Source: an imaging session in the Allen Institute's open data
# Running cells that ignore the wheel during drinking: inhibitory neurons in the visual cortex of one mouse

This mouse had a habit. After most rewards she turned her running wheel for a second or two while she drank, as fast as in an ordinary walk. The habit seems to pull apart two things that usually come together: moving the wheel, and the brain state that goes with setting off to run.

The inhibitory neurons of her primary visual cortex told the two situations apart. A third of them followed spontaneous running closely, yet those nearer the surface gave only 8% of that response when the wheel turned at the same speed during drinking. Away from rewards, even a twitch was enough to lift most of the population for a second or so. And nearly the whole population announced changes in the picture on the screen, including most of those the mouse failed to report.

## The circuit and the experiment

Cortical inhibitory neurons, or interneurons, fall into a few families. Parvalbumin cells inhibit the cell bodies of excitatory neurons, and somatostatin cells inhibit their dendrites. VIP cells mainly inhibit other interneurons and so can release the circuit from inhibition. Layer 1, at the surface, has types of its own that sit among long-range inputs. In visual cortex, the families differ in their visual responses, and even their finer subtypes differ in how they follow brain state (Bugeon et al., 2022, Nature).

Here all inhibitory families were targeted with the calcium indicator jGCaMP8s, so any family name given to a recorded cell is a guess. A two-photon microscope followed 778 cells for an hour, about 9.5 times a second, in eight planes of a column 400 µm wide. The 376 "upper" cells lay 43–153 µm down, roughly layer 1 and the top of layer 2/3. The 402 "deep" cells lay at 216–337 µm, reaching about the top of layer 4. Activity is given as ΔF/F, the change in fluorescence as a percentage of a cell's baseline.

The mouse, a six-month-old female, head-fixed and on restricted water, was in training on a change-detection task. One of eight natural images flashed for 250 ms every 750 ms, with grey in between, and licking within about 0.7 s of a change of image earned water. She caught 117 of 236 changes and also licked to 14% of comparable repeats. Late in the hour she left the task for almost five minutes to run in bouts, at up to 65 cm/s. All measurements below come from this one session.

## Wheel speed alone does not drive the running cells

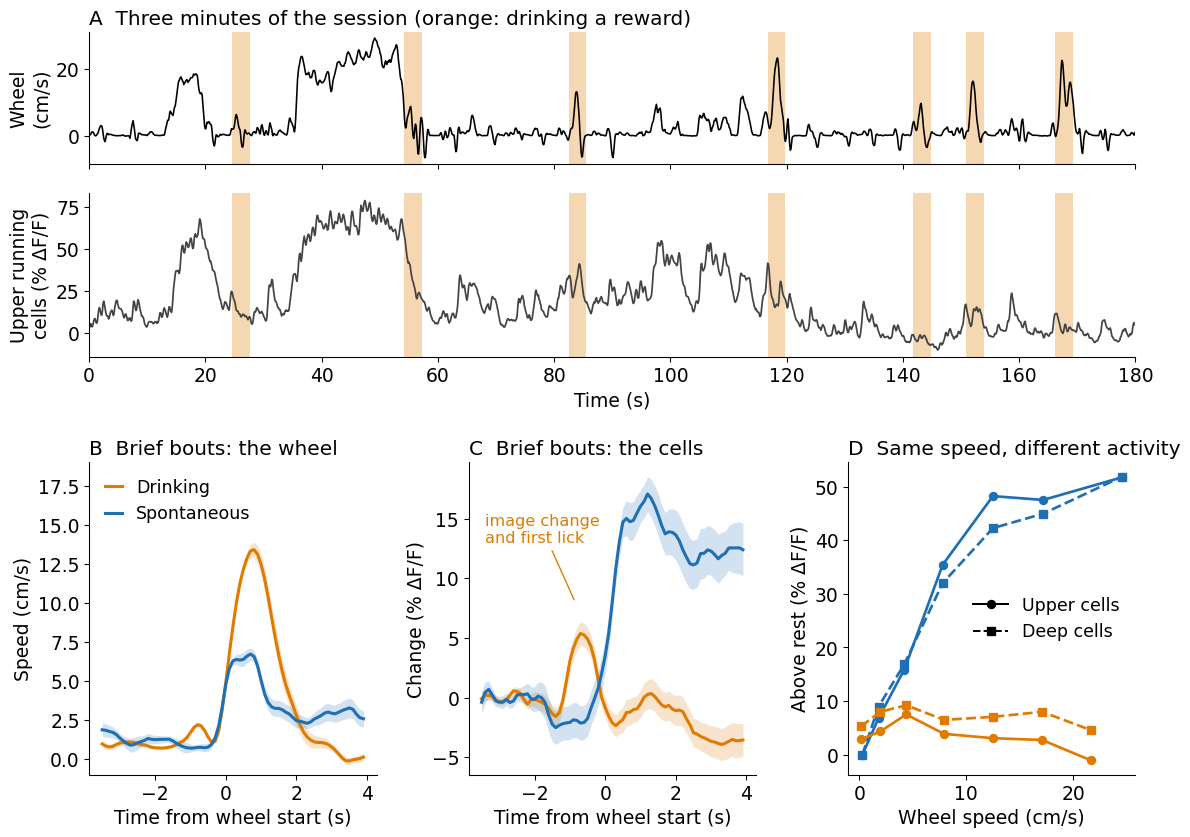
*Activity of running cells during spontaneous locomotion (blue) and during drinking (orange). Panel C shows the upper running cells. Bands in all figures are standard errors across events.*

Away from rewards, 85% of the interneurons became more active with running and only 3% less. In 276 cells the correlation with speed exceeded 0.5. These "running cells" made up about half of the population at 80–120 µm and again at 258 µm, but only 11% at 337 µm and 18% at 43 µm, where signals were faint. Their activity climbed steeply up to about 12 cm/s and then levelled off.

After 90 of the 122 rewards, the wheel also turned, at more than 5 cm/s on average. The running cells barely noticed. At a matched mean speed of 12 cm/s, the 153 upper running cells stood 43% ΔF/F above rest during spontaneous running and 3% above rest during drinking. The drinking response was thus 8% of the running response (95% interval, 1–15%). It was less than half in 152 of the 153 cells. The 123 deep running cells kept slightly more, 18%.

Drinking bouts were short, but the cells were quick enough to follow them. Within the first two seconds of movement, the upper running cells already stood 32% ΔF/F above rest in spontaneous runs, against 2% during drinking. In 37 brief spontaneous bouts, with a typical peak of only 8 cm/s, they rose by 16%. In 82 drinking bouts, with a typical peak of 15 cm/s, they changed by −1%. The gap held in both half-hours, in uncorrected fluorescence, and across all upper cells taken without selection. Some trace of speed did survive at depth, where faster drinking bouts brought slightly more activity (rank correlation about 0.3).

The upper running cells also outlasted the movement, taking two to three seconds to fall by half when a run ended. They look like reporters of a lingering state that normally accompanies running, although no pupil measurement was available to confirm it. Acetylcholine is a plausible carrier, since stimulating the basal forebrain excites VIP and layer 1 cells through nicotinic receptors (Alitto and Dan, 2013, Frontiers in Systems Neuroscience). On this reading, the mouse can move her legs at the spout without engaging that input, even though reward itself can activate cholinergic neurons, especially when it is surprising (Hegedüs et al., 2022, iScience). Alternatively, drinking may actively block the input's effect. Her movements at the spout may also differ from a true walk, which the wheel alone cannot reveal.

## Reward does not excite the upper running cells

If many upper running cells are VIP cells, as their depth and behaviour suggest, water should excite them. During early learning of an auditory task, reward activates most VIP cells across the cortex (Szadai et al., 2022, eLife).

It did not here. Between 0.5 and 2 s after a lick, these cells were 3.6% ΔF/F above their prior level if the lick earned nothing, and only 0.3% above it if the lick earned water. Seventy-two of the 153 were significantly less active after a rewarded lick, and four were more active. No late rise followed in the next four seconds. Their one brief rise on rewarded trials came with the image change and the first lick, before drinking began.

One guess is that reward recruits such cells only while it is surprising, and this mouse already knew what the spout delivered. Another is that the upper running cells are mostly not the VIP cells of that study.

## A twitch lifts most interneurons, with or without a lick

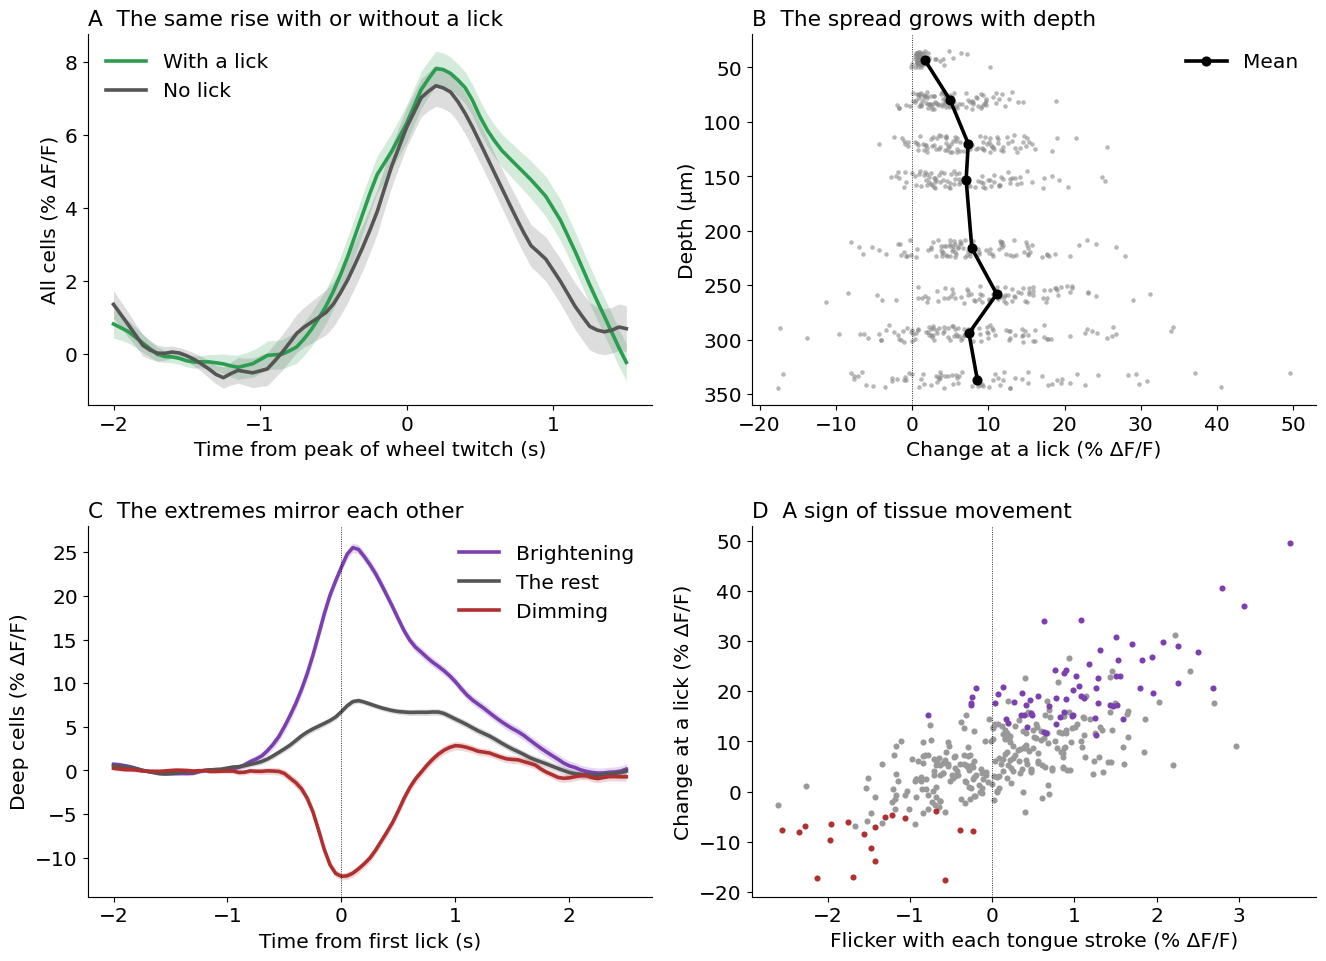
*A: the population around equal twitches of the wheel. B, C: responses to unrewarded licks. D: each deep cell's response against its flicker during drinking; opposite signs mean opposite phases of the tongue stroke, and colours follow C. B–D omit cells at the edge of the field.*

The mouse often tried the spout when nothing had changed. On 254 such occasions she was not running and no reward was near, though the wheel typically twitched just before the lick. Three quarters of the interneurons rose around these licks, and the population as a whole by about 7% ΔF/F. The rise reached half height about 0.3 s before the tongue touched the spout and had halved again by 1.2 s after. It averaged 2% at 43 µm, 5% at 80 µm and 7–11% in every plane below.

The lick itself added almost nothing. Ninety twitches with a lick raised the population by 6.7% ΔF/F, and 84 equal twitches without one by 6.2%. The diffuse mesh of inhibitory fibres in the deep planes brightened by about 5% in both cases. The likely source is a brief, widely shared input tied to movement or arousal. That so small a movement suffices makes the weak response to much faster turning during drinking more striking.

Some cells seemed to care about the lick in particular. Ninety-two, 84 of them deep, brightened by 22% ΔF/F on average, while 29 others, nearly all deep, dimmed sharply. Most of this contrast is probably the brain shifting as the mouse reaches for the spout, which carries some cells into focus and others out. The two groups departed from the rest as mirror images. During drinking they flickered in opposite phase with each stroke of the tongue, six times a second, and a deep cell's flicker predicted its apparent lick response (correlation 0.74). At twitches without a lick, both groups rose much like their neighbours.

Frontal axons in visual cortex do carry lick-related activity (Broom et al., 2022, Cell Reports), so a smaller true lick signal may lie underneath. This session cannot establish a class of lick cells.

## The population detects changes that the mouse misses

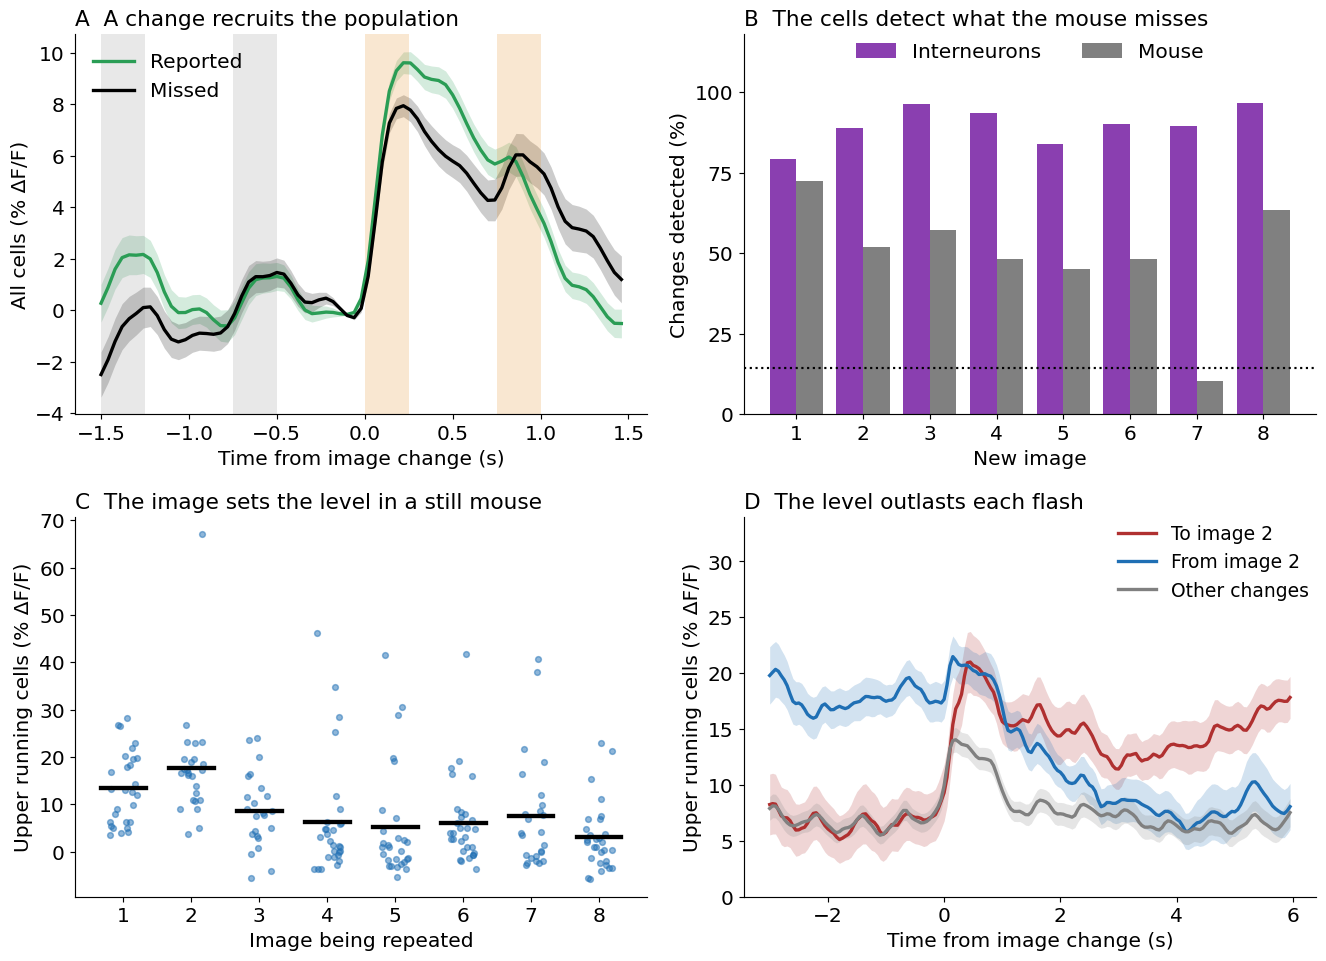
*A: mean response to changes; grey bars mark the old image and orange bars the new. B: detection by the cells and by the mouse at the same false-alarm rate (dotted line). Licks too late for a reward count as misses. C, D: sustained activity of the upper running cells; each dot is one series of repeats. Image numbers are arbitrary.*

A new image drove 90% of the interneurons significantly harder than repeats of that same image did, with at least 82% responding at every depth. The mean response was 8.7% ΔF/F, against 2.2% for a repeat, and it was back to 3.0% by the third flash. The extra drive was largely indifferent to what a cell preferred. A change raised the response to a cell's best image from 4.4 to 11.8%, and to its worst from 0.1 to 6.1%.

This signal was more dependable than the mouse. A weighted sum of the cells' activity in the first 300 ms, tested on held-out trials and allowed the mouse's own false-alarm rate, detected 90% of changes to her 50%. Often she was merely slow: on 49 of her 119 misses she licked too late for water but within 1.5 s. Allowed that long, she answered 71% of changes, and 29% of repeats. Yet the cells also detected 87% of the 68 changes she left unanswered, including 27 of 33 on which she neither licked nor ran. During her long run she caught none of 25 changes, and the cells caught 24.

The mouse had a particular blind spot for image 7. She reported 3 of 29 changes to it, no better than her false-alarm rate, while the cells detected 26. That image did give the smallest excess over its own repeats, so a sensory contribution is possible. Overall, though, the early response was only a little larger on hits than on misses (8.5 against 7.2% ΔF/F), and with image identity accounted for, the difference was not significant.

The likely mechanism is adaptation. A new image drives excitatory neurons that have not been adapted by repeats, and interneurons that pool many of them receive a surge whatever the image. Most of this mouse's failures probably arose later, in whether and how quickly other circuits used the signal.

## The image sets a sustained level of inhibitory activity

Running cells were visual as well, in a way that their flash responses hide. With the mouse still, the upper running cells sat at 3% ΔF/F while image 8 was repeating and at 18% during image 2. That span is about a third of the effect of running. The difference was undiminished at the end of each grey gap, and took about three seconds to fade once image 2 was replaced.

Sustained activity depended on the image in 92% of all interneurons, and 54% of those cells favoured image 2, where an even split would give 12.5%. The brief responses to each flash were more varied: 53% of cells were selective, and only 26% of those favoured image 2.

Preferences were stable. Among selective cells, the profile of sustained activity across images correlated at a median of 0.85 between the two half-hours, close to the 0.91 between interleaved samples. Two thirds kept the same best image, against 30% for randomly paired cells. Patterns from the first half-hour identified over 99% of repeated images in the second. On the first flash after a change they identified at best 60%, and almost every error named the previous image. Slow calcium signals must account for part of that lag.

Why one image dominated is unknown. VIP cells favour low contrast and somatostatin cells high contrast (Millman et al., 2020, eLife), so image 2 may have placed a faint region over this patch of cortex and tipped the balance between them. It might instead have altered pupil size or arousal. Either way, the activity of these cells cannot be read as brain state without knowing what is on the screen.

## Activity is dense, and its structure survives without images

With the mouse still, repeated flashes excited 33–38% of cells in each upper plane and 63–79% in each deep plane. The mean response was 0.8% ΔF/F above and 3.0% below, rising to 2.4% and 5.5% during spontaneous running. This gradient fits the upward flow of visual drive from layer 4, or a changing mix of families with depth. Conversely, roughly a third of upper cells rose late in the grey gap, twice the share among deep cells. VIP cells ramp in this way between familiar images (Garrett et al., 2020, eLife), but with a fixed rhythm, anticipation cannot be told from rebound.

The cells fluctuated continuously instead of producing rare, isolated events. The skewness of their activity, which is large for cells that are mostly silent, had a median of 0.7 and never exceeded 3. A typical selective, flash-driven cell answered three or four of the eight images at more than half its best response.

The screen stayed blank only briefly, giving 34 usable seconds. Even so, pairs of cells that fluctuated together during the task tended to do so on the blank screen. The two patterns of pairwise correlation agreed at 0.51, nearly as well as equally short pieces of the task agreed with the whole. Much of this coordination therefore needs no image, and probably comes from shared state and movement.

## A small upper ensemble goes its own way

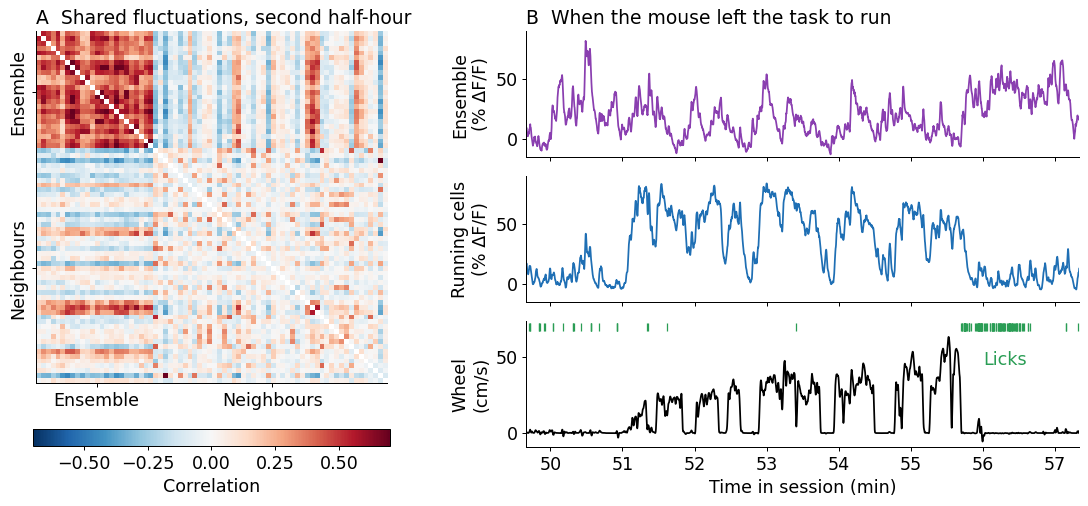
*A: correlations among 24 ensemble cells and 48 random neighbours, after allowing for images, behaviour and the population average. B: the ensemble and the upper running cells around the long run.*

Twenty-four cells, all between 80 and 153 µm and 8% of the cells there, shared fluctuations that images, running, licking and reward did not explain. Picked out in the first half-hour, they correlated at 0.43 in the second, against 0.02 among their neighbours. The group had no sharp boundary: about 18 more cells, nearly all upper, followed it more loosely. Its members were scattered across the field, and pairs more than 200 µm apart still correlated at 0.36. Pairs in different planes were about as alike as pairs in one plane, and the tissue around them was scarcely more correlated than tissue elsewhere. Neither stray light from neighbours nor double counting explains them.

Other tight groups existed, but most consisted of running cells. This one had a median correlation with speed of 0.07, against 0.49 for its neighbours, and the low figure hid a change of behaviour. During the early walks the ensemble rose from 17 to 39% ΔF/F. During the long run off task it surged only briefly and averaged 15%, while the running cells stood near 60% whenever the mouse was moving. When she stopped and went back to licking, the ensemble rose to 37% and the running cells fell to 6%.

That reversal happened once, so a link to task engagement is only a guess. The firmer result is the coupling. A narrow range of depth, scattered positions and shared tastes (20 of the 24 were least active during one of the same two images) are what one would expect of a single molecular subtype with its own input, or with electrical synapses among its members. Identifying the genes these cells express would test that idea.

Within a third of a millimetre, then, inhibitory cells carried a near-universal signal for visual change, a level set by the current image, a brief shared rise with small movements and a large, lingering rise with running. Wheel speed, the usual stand-in for brain state, stopped predicting that last signal when this mouse drank.

